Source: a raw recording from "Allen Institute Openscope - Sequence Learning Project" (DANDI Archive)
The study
Head-fixed mice on a running wheel passively watch three 2 s greyscale natural movie clips (A, B, C) while two-photon microscopy images four visual cortical areas at two depths each. Random-order sessions come before and after training sessions, in which A-B-C is repeated for 50 min and then followed by 20 min of random order. The study asks whether cortical neurons come to predict a learned sequence, and whether this is common to several areas.

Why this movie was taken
It is one of many recordings, an excerpt not chosen for its content. Awake female mouse 686385 (161 days, Cux2-CreERT2;Camk2a-tTA;Ai93) expresses GCaMP6f in upper-layer excitatory neurons; it brightens when a cell fires. Area LM, 260 µm deep, one plane; repeats 311-321 of 500, after one earlier training session. Left: fluorescence. Right: dF/F against each pixel's median in this clip, 0 to +34%; flickering speckle is noise. Clip 0-59.26 s, 142 frames about 0.42 s apart, each averaging 4 raw frames, so faster changes are blurred; 1.19 µm per pixel; motion-corrected and smoothed. Clips run back to back: A starts at 0.7 s and about every 6 s after, B 2 s and C 4 s after each A. Recorded running speed is 0 throughout.

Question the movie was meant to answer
Which cells or regions, if any, change in brightness, when, and is there any relation to the clips?

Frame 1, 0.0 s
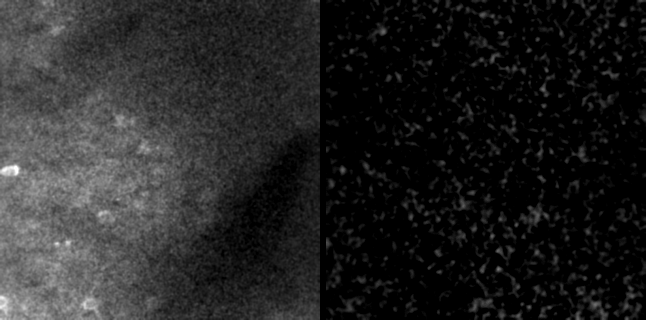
This is upper-layer cortex in LM, a higher visual area, where excitatory neurons combine input from primary visual cortex with local recurrent and feedback signals. When such a neuron fires, calcium enters through voltage-gated channels and binds GCaMP6f, which brightens quickly and then fades over a few hundred milliseconds, so closely spaced spikes merge, especially at this frame averaging. The mouse has already had one training session of A-B-C. If the circuit has learned the order, some cells might respond selectively to a clip or fire ahead of an expected one, but an ordinary visual response would also recur every 6 s, so periodicity alone would not show prediction.

By the stated timing, the end of a clip C is on screen, with A due at 0.7 s. The population looks quiet: a few somata stand out in the well-labelled half of the field, some as rings because the indicator is largely kept out of the nucleus, amid diffuse neuropil. Their resting brightness may reflect indicator level as much as firing. The dark oblique band is probably the shadow of an overlying blood vessel, which limits detection there. dF/F shows only speckle, with no soma above it. With the animal stationary, running-related drive should be low.

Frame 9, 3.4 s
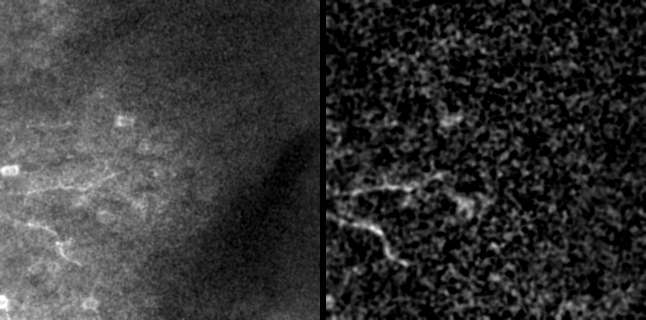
Individual LM neurons now fire in brief, scattered events rather than as one population volley. During A, a soma cut off by the corner of the well-labelled tissue brightens from about 1.7 s, peaks near 2.1 s, when another soma nearby flashes, and is still slightly raised in early B. A process leading from the corner soma shows at 2.5 s, as expected if spikes also load its dendrite. A different soma starts to brighten at 2.5 s, is strongly bright at 2.9 s, just after B begins, and is almost back to baseline by 3.4 s. A short burst explains this, since GCaMP6f can clear a modest rise within a frame or two here.

At 3.4 s, two long, thin processes, one straight and one curved and probably dendrites, light up along their lengths by about 14%. Spikes back-propagating from the soma, or a dendritic calcium event, could load a branch this quickly; their parent cell cannot be identified. The resting somata keep their place and outline, so a shift of the branches into focus is less likely, though not excluded. Diffuse dF/F climbs from mid-A to about 4% above its usual level at 3.4 s, perhaps as neuropil answers the clip. With one pass through A and into B, none of this can yet be tied to clip content or expectation.

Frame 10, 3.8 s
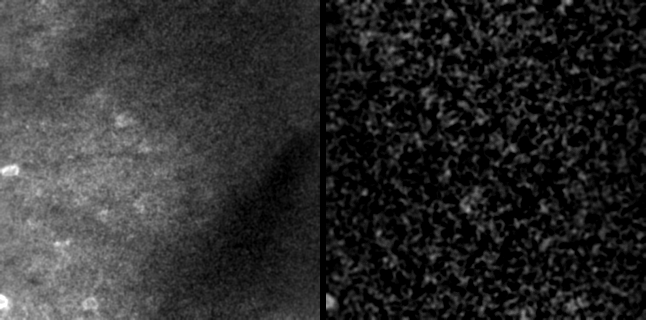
The dendritic event is already over: the two branches lose almost all of their 14% rise within one frame. Thin dendrites can pump calcium out quickly because of their high surface-to-volume ratio, and GCaMP6f fades within a few hundred milliseconds, so a small event can disappear in 0.42 s. The resting somata neither shift nor change outline in this step, so brief movement along the optical axis is not needed to explain the loss, although one plane cannot rule it out.

Midway through B, the population is mostly quiet. The corner soma stays about 10% bright while its surroundings dim, which favours real firing, though it sits at the edge of the field. A faint patch of neuropil or soma persists between the end of the straight dendrite and the vessel shadow. Diffuse dF/F has fallen by about half. None of this can yet be tied to the clip.

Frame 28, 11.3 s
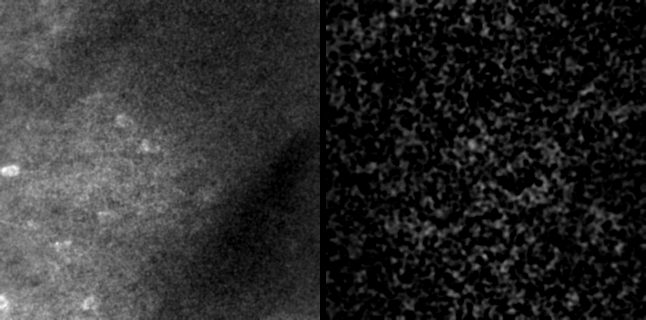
The corner soma gives the first repeating response, and it recurs late in two clips. It peaks at 4.2-4.6 s, late in B, fades through C and rests from 7.1 to 7.6 s. It peaks again at 8.0-8.4 s, late in A and before B starts, fades in early B, and rises once more at 10.1-10.5 s, late in B. It had also brightened late in the first A. Both passes therefore hold a rise late in A and another late in B. Visual features near the end of both clips could drive this; the late-A rise could also anticipate B. Two passes cannot separate these, or exclude chance.

Other neurons fire sparsely and in turn, each for one or two frames. A soma beside the narrow end of the vessel shadow fires strongly at 4.6 s, as B ends, while the soma of 2.9 s is weakly raised at 4.6-5.0 s. At 8.4 s a soma at the flank of the shadow fires, and at 9.2 s, early in B, one near the end of the straight dendrite. None of them repeats at the same phase of the other pass. A soma beside the curved dendrite is weakly raised at 10.1-10.5 s, but diffuse dF/F also peaks then, about 4% up, so part of that may be neuropil.

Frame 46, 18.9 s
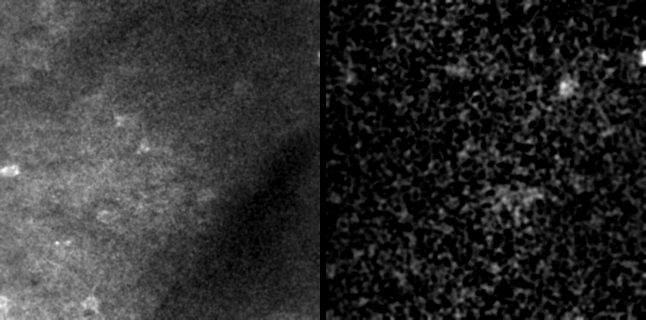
The strongest somatic event so far comes at the change from A to B. The soma that fired at 2.9 s brightens by about 40% at 14.7 s, is still strong at 15.1 s, weak at 15.6 s and gone by 16.0 s. Fine processes beside it also light at 14.7 s, as expected if spikes load the nearby dendrites. It also fired around the start of the first B but was silent at the second, so a clip link is unreliable.

The corner soma keeps its late-B rise and loses the late-A one. It is at baseline through A (13.9 s) and early B, brightens only at 16.4 s, and is back down by 16.8 s. It has now risen late in B in all three passes, while late A worked in only two. Late-B content, or anticipation of C, would both fit. The soma at the narrow end of the vessel shadow brightens weakly at 16.8 s, as C begins, close to the phase of its 4.6 s flash.

At 18.9 s, 0.2 s into A, two cells in the weakly labelled tissue brighten. One, cut off by the field edge, was also raised at 11.8-12.2 s, mid-C; the other was already rising at 18.5 s, so its spikes began late in C. An accompanying central patch is diffuse and less secure.

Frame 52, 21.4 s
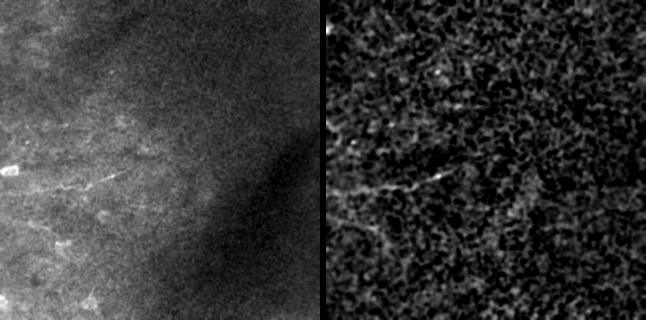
A set of dendrites carries a real calcium event early in B. At 21.0 s, about 0.2 s after B starts, at least three long processes brighten together along their lengths, while background dF/F stays low and the resting somata keep their place, so a focus shift explains this onset poorly. The straight and curved branches are the same two that lit at 3.4 s, also early in B, so the event recurs in one set of branches. They run in from the field edge, so they may belong to one neuron outside the field, loaded by back-propagating spikes or a dendritic spike. A separate small spot brightens with them.

By 21.4 s the branches have dimmed to about half, as calcium clearance predicts, while diffuse dF/F jumps to about 4.5%. No such event came early in the second or third B, so two occurrences do not establish a clip response.

The cells in weakly labelled tissue seen at 18.9 s are at baseline by 19.3 s. The edge cell loses its whole rise in one frame, abrupt even for a short burst, so movement at the field edge may contribute. The corner soma rises weakly at 19.8-20.2 s, late in A, and not yet in this B.

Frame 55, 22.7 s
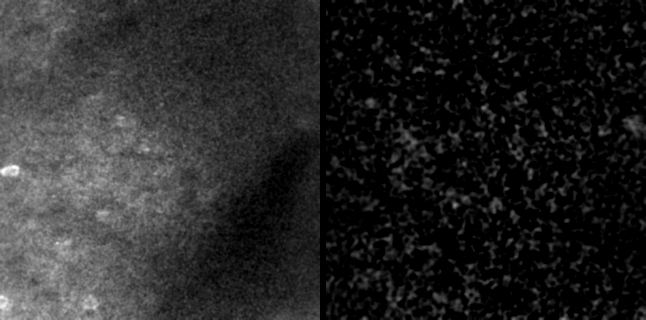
The dendritic event is over by mid-B, and the local population returns to quiet by the B-to-C change. The branches, raised 16% at 21.0 s and 8% at 21.4 s, are at baseline by 21.9 s and do not return. Thin dendrites can clear calcium this quickly because of their high surface-to-volume ratio, though three frames cannot give a decay time.

Diffuse dF/F peaks at 21.9 s, about 5% above its usual level, and then falls across the field by 22.7 s. It also peaked during B at 3.4, 10.1 and 15.6 s, so it follows the clip more regularly than any soma does. Neuropil activity driven by B would explain this; in V1, neuropil responds to visual stimuli more reliably than neighbouring cells (PMC5519560). A blurred patch near the field edge brightens only at 21.9 s, too briefly and vaguely to call firing.

The corner soma shows only a slight, unconvincing rise in this B, having been active late in the previous three, so its link to B is not fully reliable. The soma at the narrow end of the vessel shadow is faintly raised at 22.7 s, as B ends, as it was near this phase at 4.6 and 16.8 s. It is a weak candidate for late-B content or expectation of C.

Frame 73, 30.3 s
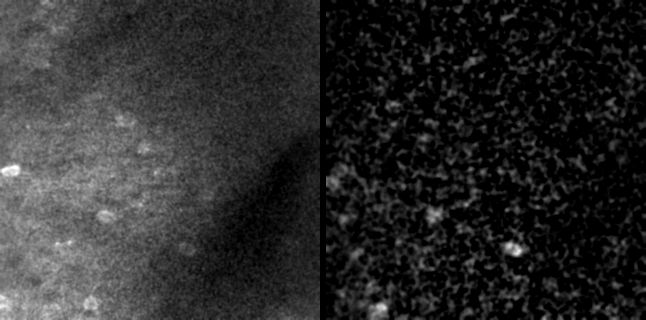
The same dendrites carry a stronger calcium event at 29.4 s, about 0.6 s into C. The straight and curved branches rise by about 21% together with finer ones, dim to 7% at 29.8 s and are gone by 30.3 s. Diffuse dF/F stays near its usual level, so a change confined to the branches, from back-propagating spikes or a dendritic spike, explains this best. The earlier events fell early in B, so this tree is not tied to one clip.

Late in the preceding C, two neurons fire together. A soma near the field edge brightens at 24.4 s, reaches about 45% at 24.8 s, as A begins, and is nearly clear at 25.2 s; one in the weakly labelled tissue is raised at 24.4-24.8 s. Late-C content or anticipation of A could cause this, but neither cell did so in the earlier passes. LM is then quiet through A and most of B, with low diffuse dF/F and only a weak rise in late B.

At 30.3 s, late in C, a soma at the flank of the vessel shadow brightens as a ring, as expected if calcium loads indicator around a nucleus that largely excludes it. This is the cell that fired at 8.4 s, late in A, so its phase varies. A mid-field resting soma and a cell at the field edge also begin to brighten.

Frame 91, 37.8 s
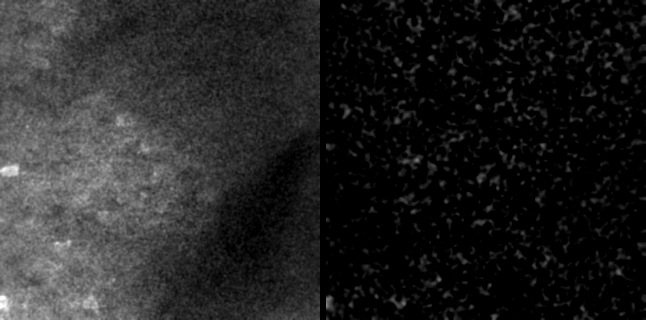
LM neurons fire strongly in turn, and the dendrites are active twice more. The mid-field soma already rising at 30.3 s peaks at 30.7 s, just before A, with a process lit beside it, and is almost clear at 31.1 s. At 31.1 s a second soma at the flank of the vessel shadow, different from the 30.3 s cell, flashes. The curved branch then brightens weakly at 31.5-31.9 s, during A.

In B, a central soma and one at the far field edge brighten together at 33.6 s. The edge cell peaks at 34.0 s and is nearly gone by 34.9 s. The central soma dips at 34.0 s, climbs again to about 45% at 34.9 s, just after C begins, and drops to a small residue at 35.3-35.7 s, so it probably fired two bursts. Neither had a comparable burst in the five earlier Bs.

At 35.3 s, about 0.5 s into C, several branches light along their lengths by about 22%, much as at 29.4 s. They are still 13% up at 35.7 s and clear by 36.1 s. The early-C phase thus repeats in two consecutive passes, but the events in A and early B argue against locking to one clip. Apart from a faint soma early in A at 37.4 s, the population is quiet by 37.8 s, and the late-C cell of 30.3 s did not recur.

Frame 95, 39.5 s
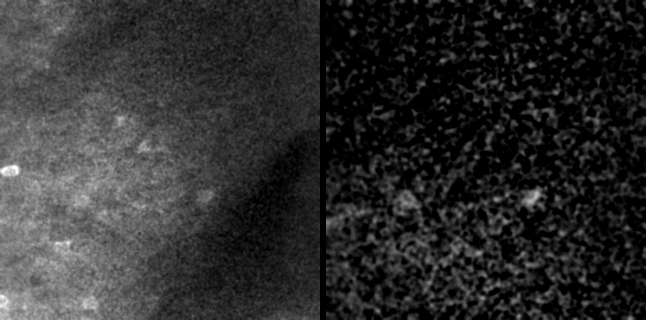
LM stays quiet through the end of A, then two or three neurons brighten in turn during B, the clearest at 39.1 s, about 0.3 s after B starts. That cell, an already visible soma beside the curved dendrite, rises about 10% over a fairly low background and is near baseline at 39.5 s. A few spikes are plausible, and a fall within one frame is reasonable for so small a GCaMP6f signal.

At 39.5 s a soma at the flank of the vessel shadow appears as a ring, and another, the cell that fired strongly at 14.7 s, brightens faintly. The flank soma is the one that flashed early in A at 31.1 s, not the cell of 8.4 and 30.3 s, so its timing fits no single clip. Diffuse dF/F rises in the same frame from its low point in A, mostly in the lower half of the field, and one resting soma changes outline, so neuropil or a small focus shift may add to these weak signals.

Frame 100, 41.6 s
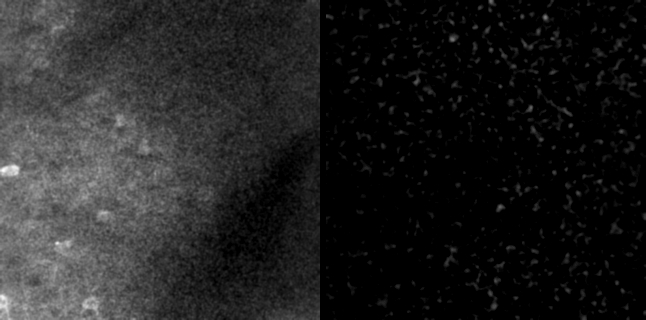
The LM neuron beside the curved dendrite fires strongly in the second half of B. Weakly raised at 39.1 s and near its resting level at 39.5 s, it is about 40% brighter at 39.9 s and brightest at 40.3 s, when its soma looks filled and short processes stand out beside it. A spike burst lasting into a second frame, with calcium also entering the proximal dendrites, would explain this. Nearby resting somata change little, so focus cannot account for it. The signal halves by 40.8 s and is near baseline at 41.2 s, plausible for GCaMP6f, though the display limit may hide the true peak.

This cell had no comparable burst in earlier B passes, only a weak rise late in the second B at 10.1-10.5 s, so a response to late-B content, or anticipation of C, is only a possibility. The flank soma and the fainter one of 39.5 s are gone by 39.9 s, which suits either a small transient or a brief focus shift. By 41.6 s, early in C, dF/F is about 4% below its usual level across the field, after a high in B; quieter neuropil could explain this.

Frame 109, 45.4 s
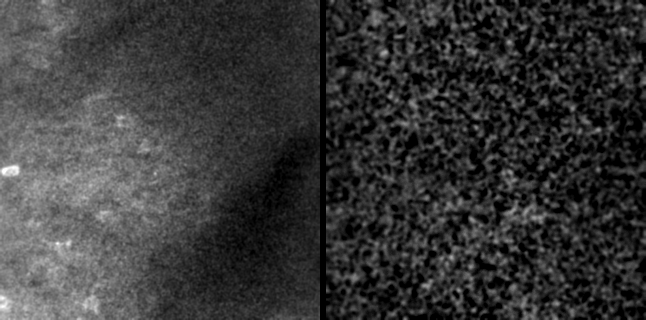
No LM neuron gives a convincing burst from early C, through A, to 0.6 s into the next B; the main change is shared across the field. Diffuse dF/F is low in A, about 3% below usual at 43.7 s, and then jumps to 5% above it at 45.4 s, early in B. In each of the seven earlier passes it was also higher in early B than in the A before, so the change follows the clips. The extra light is larger where the tissue is brighter, as expected of fluorescence and not of an even glow from the screen. It reaches the vessel shadow in proportion, which out-of-focus and scattered light would explain, and the resting somata do not move or change outline. Synchronous neuropil activity driven by B is therefore the likeliest cause, though a small optical change cannot be excluded in one channel.

A faint soma near the field edge brightens at 43.3 s, early in A, as it did at 7.1 and 37.4 s, but not in the other As. A vague patch beside the corner soma is faintly raised at 44.1 and 44.6 s, perhaps local neuropil. The dendrites lit early in B at 3.4 and 21.0 s show no such event now, further weakening a link to B. Nothing clearly anticipates A or B.

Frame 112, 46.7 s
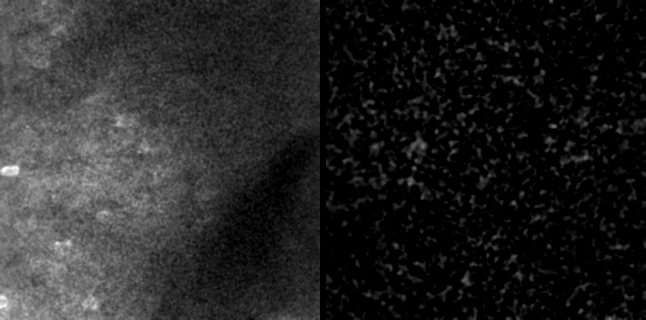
LM produces no strong burst in the second half of this B. One neuron in the well-labelled tissue gives a weak candidate for firing: a soma-sized patch appears at 46.2 s, when a faint cell also becomes visible in fluorescence, and a trace remains close by at 46.7 s although the surrounding dF/F has collapsed. A small calcium rise with GCaMP6f decay fits. The soma beside the curved dendrite also brightens slightly at 46.2 s, about 8%, at nearly the phase of its strong burst at 40.3 s. That could be a small response in the same cell, but it is close to noise, so a repeat late in B is not shown.

The diffuse rise stays high at 45.8 s, about 5% up, recedes at 46.2 s, and is gone by 46.7 s, as B ends, including in the weakly labelled tissue and the vessel shadow. Neuropil quietening after its response to B fits this time course, since the same fall closed earlier B rises. Nothing clearly anticipates C, due about now.

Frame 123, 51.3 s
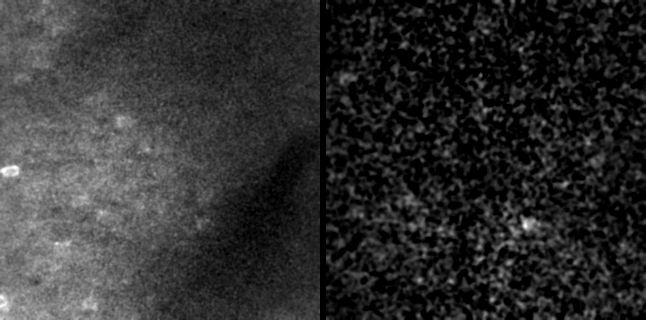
Two neighbouring neurons at the flank of the vessel shadow probably fire at different times. The first brightens at 47.5 s, about 0.7 s into C, and is gone by 48.3 s, a fall GCaMP6f allows. It is the cell seen at 31.1 s, early in A, and at 39.5 s, in B, so it has now brightened weakly in all three clips and has no clip preference. The second, a different soma slightly farther along the shadow, stands out at 51.3 s, about 0.5 s into B, although one frame cannot show whether it persists. At 48.3 s a central patch brightens weakly and is gone by 48.8 s. From 49.6 to 50.4 s, during A, the population is quiet, with no strong build-up before B.

Diffuse dF/F is low in A, about 2% below usual at 49.6 s, and rises again to 2.5% above it at 51.3 s, as it did at a similar phase of B at 3.4, 21.4, 39.5 and 45.4 s. This regularity favours neuropil driven by the clip over chance movement. A smaller rise at 47.5 s, in C, shows that B is not its only trigger.

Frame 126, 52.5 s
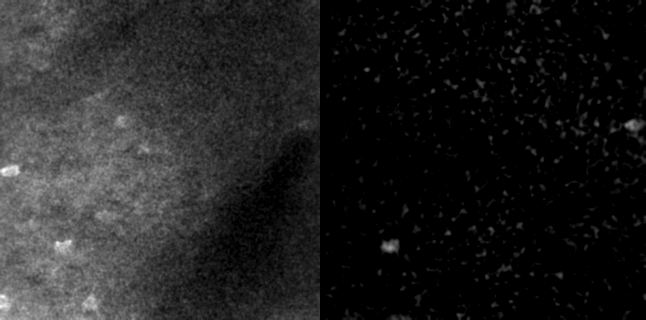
The neuron beside the curved dendrite fires strongly in the second half of B. Its soma is near resting brightness at 51.3 s, about 40% up at 51.7 s and 50% up at 52.1 s, when it looks filled. A burst lasting into a second frame explains this better than focus; by 52.5 s a weak signal remains, consistent with calcium clearance.

This is the soma that fired at 39.9-40.3 s, now within about 0.3 s of the same phase of B, and that rose slightly at 46.2 s. A variable response to late-B content is plausible, but anticipation of C cannot be separated from it.

The flank cell of 51.3 s is gone by 51.7 s. The soma at the narrow end of the vessel shadow emerges at 52.5 s, late in B, as it had more strongly at 4.6 s and faintly at 16.8 and 22.7 s. Firing is plausible, although a fine process sharpens too, so focus may contribute. The shared dF/F again drops late in B, from 3.5% above usual to 4% below it, as at 46.7 s, consistent with neuropil falling quiet after its response.

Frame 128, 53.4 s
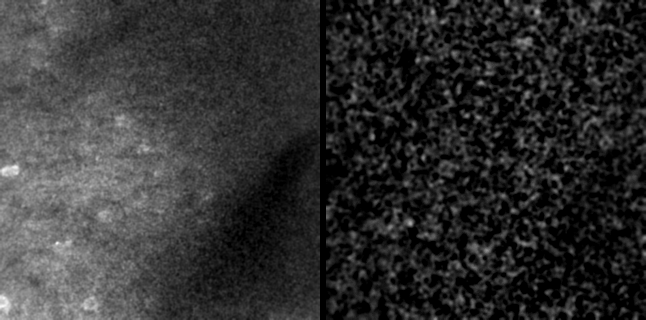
The neuron beside the curved dendrite has finished its burst: its soma, still weakly raised in dF/F at 52.5 s, is at background by 53.0 s, about 0.2 s into C. Firing therefore does not continue into C, and calcium clearance fits this last step. The soma at the narrow end of the vessel shadow is also back to baseline, as a small GCaMP6f transient would be after one frame. The fine process that sharpened with it fades too, so a slight focus change remains possible.

No new neuron clearly fires early in C; the small spots at 53.4 s barely exceed the speckle. Instead diffuse dF/F recovers from about 4% below its usual level at 52.5 s to 3% above it at 53.4 s, first in the weakly labelled tissue and then across the field. Somata do not account for this. Neuropil responding to the onset of C is plausible, since smaller rises also came early in C at 35.3 and 47.5 s, but 41.6 s was low. Its reach into the vessel shadow does not argue against neuropil, because the light left there is probably mostly scattered or out-of-focus fluorescence.

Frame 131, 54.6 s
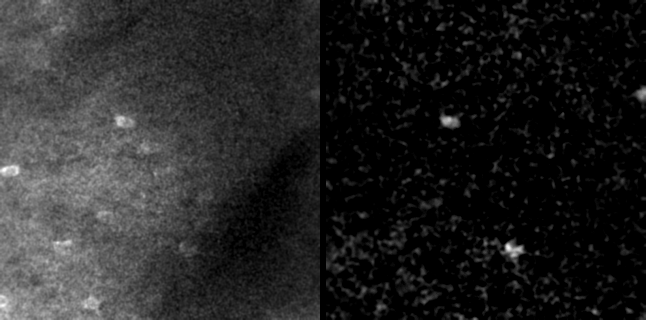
A central LM neuron fires a strong burst midway through C. Its soma is faintly visible but not raised at 53.4 s, brightens clearly at 53.8 s and reaches the display limit at 54.2 s, more than 50% up, while the nearest resting soma changes little. Firing that continues across two frames fits this growth better than focus. By 54.6 s a weaker signal remains, consistent with GCaMP6f clearance once spiking slows, though the hidden peak prevents a decay estimate. This is the soma that fired from 33.6 to 34.9 s, mid-B to the start of C, so its bursts share no fixed phase.

At 54.6 s, just before A is due, a soma at the flank of the vessel shadow and another cut off by the field edge brighten as background dF/F falls, a contrast that suggests firing. The flank soma is the one seen late in C at 30.3 s and late in A at 8.4 s. It was silent late in the other Cs, and its event before B is as strong as those before A, so a specific anticipation of A is not supported. The continued wide swings in diffuse dF/F fit shared neuropil activity or an optical change.

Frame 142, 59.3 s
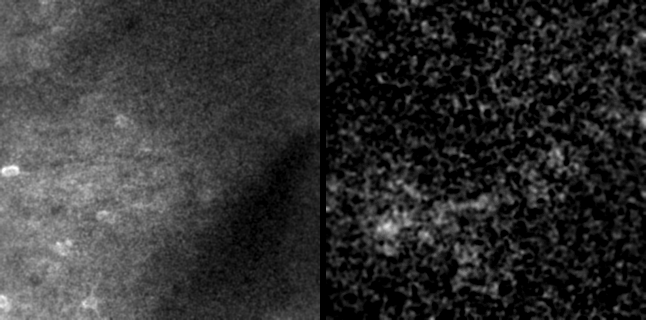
LM finishes the central burst early in A, falls quiet, and then the neuron beside the curved dendrite probably fires weakly again late in B. The central soma keeps only a trace of raised calcium at 55.1-55.5 s, as expected of GCaMP6f clearance, while the flank and field-edge cells fade and dF/F is about 5% below usual across the field. No soma clearly fires at 56.3-57.6 s. At 58.4 s, about 1.6 s into B, the soma beside the curved dendrite brightens by about 12%, although its fuller outline means focus may contribute. It has now risen in the second half of each of the last four Bs, strongly at 40.3 and 52.1 s and weakly at 46.2 and 58.4 s. In the six earlier Bs it rose only weakly, at 10.5 and perhaps 22.3 s. Late-B content and anticipation of C remain inseparable.

Diffuse dF/F rises only to its usual level in this B, but that is still above the preceding A, as in all ten passes. At 59.3 s, early in C, it rises further, most in the well-labelled tissue, including a band like a process. This uneven pattern favours neuropil activity. Early-C rises at 35.3, 47.5 and 53.4 s suggest a lesser link to C, but 41.6 s was low.

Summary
Excitatory neurons in LM combine visual cortical input with local and feedback signals, and their spikes admit calcium that brightens GCaMP6f. In this stationary mouse, most cells stayed quiet while a few fired brief, scattered bursts. The strongest somatic events, 35-50% or more above rest, came from a soma between the two main dendrites at 14.7-15.1 s, one near the field edge at 24.8 s, a mid-field soma at 30.7 s, a central soma at 33.6-34.9 and 54.2 s with a far-edge cell at 33.6-34.0 s, and a soma beside the curved dendrite at 39.9-40.3 and 51.7-52.1 s. One set of dendrites entering from the field edge lit repeatedly: 3.4 and 21.0 s (early B), 29.4 and 35.3 s (early C, the strongest), and weakly at 31.9 s (A). Diffuse dF/F swung by several percent with the clips: lowest in mid-A, highest in early to mid-B, with a smaller rise early in C. It scaled with tissue brightness, and resting somata neither shifted nor consistently changed outline with it, so neuropil activity is the likeliest cause, with a small optical or focus contribution not excluded.

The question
Yes in part. The most regular relation to the clips is diffuse: dF/F was higher in early to mid-B than in the preceding A in all ten passes (by 1 to 7 percentage points). Another fixed-order session of this mouse shows the same low A and high B. In a random-order session, when it was often running, B was still slightly above A and grey screen was lowest, which points to clip content more than learned order. Single cells are weaker. The corner soma rose late in B in the first three passes (4.2-4.6, 10.5, 16.4 s) and late in A in the first two (2.1, 8.0-8.4 s), then only weakly. The soma beside the curved dendrite rose 1.1-1.6 s into the last four Bs, two strongly and two weakly (40.3, 46.2, 52.1, 58.4 s), and only weakly before. Late-B content and anticipation of C cannot be separated in a fixed order. The central soma, the vessel-flank somata and the dendrites fired at differing phases.

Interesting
1. The neurons taking part late in B change over the minute: the corner soma fades and the soma beside the curved dendrite takes over. This could mean drifting responsiveness, changing arousal, or chance, because the cells were picked for being active. Confidence is low to moderate. Trace both through all 500 repeats, compare with pupil size, and test B in random-order sessions.

2. The same branches light five times without a visible parent soma, in all three clips. They could belong to one neuron outside the field, loaded by back-propagating or dendritic spikes. I am confident of calcium at 21.0, 29.4 and 35.3 s, less so of its origin; the weak event in A lit mainly the curved branch, which may hint at branch-level events. Faster volumetric imaging of sparsely labelled cells, including the soma, would test this.

3. The shared signal follows the clips better than any single neuron here. In V1, neuropil responds to visual stimuli more reliably than neighbouring cells (PMC5519560), so LM neuropil may be carrying pooled input about the clip. Confidence in the clip link is fairly high, in a purely neural source moderate: blood-flow or focus changes locked to the clip could mimic it. Recording a calcium-independent fluorophore, and the detector with the laser off, then averaging across repeats, would separate the causes.

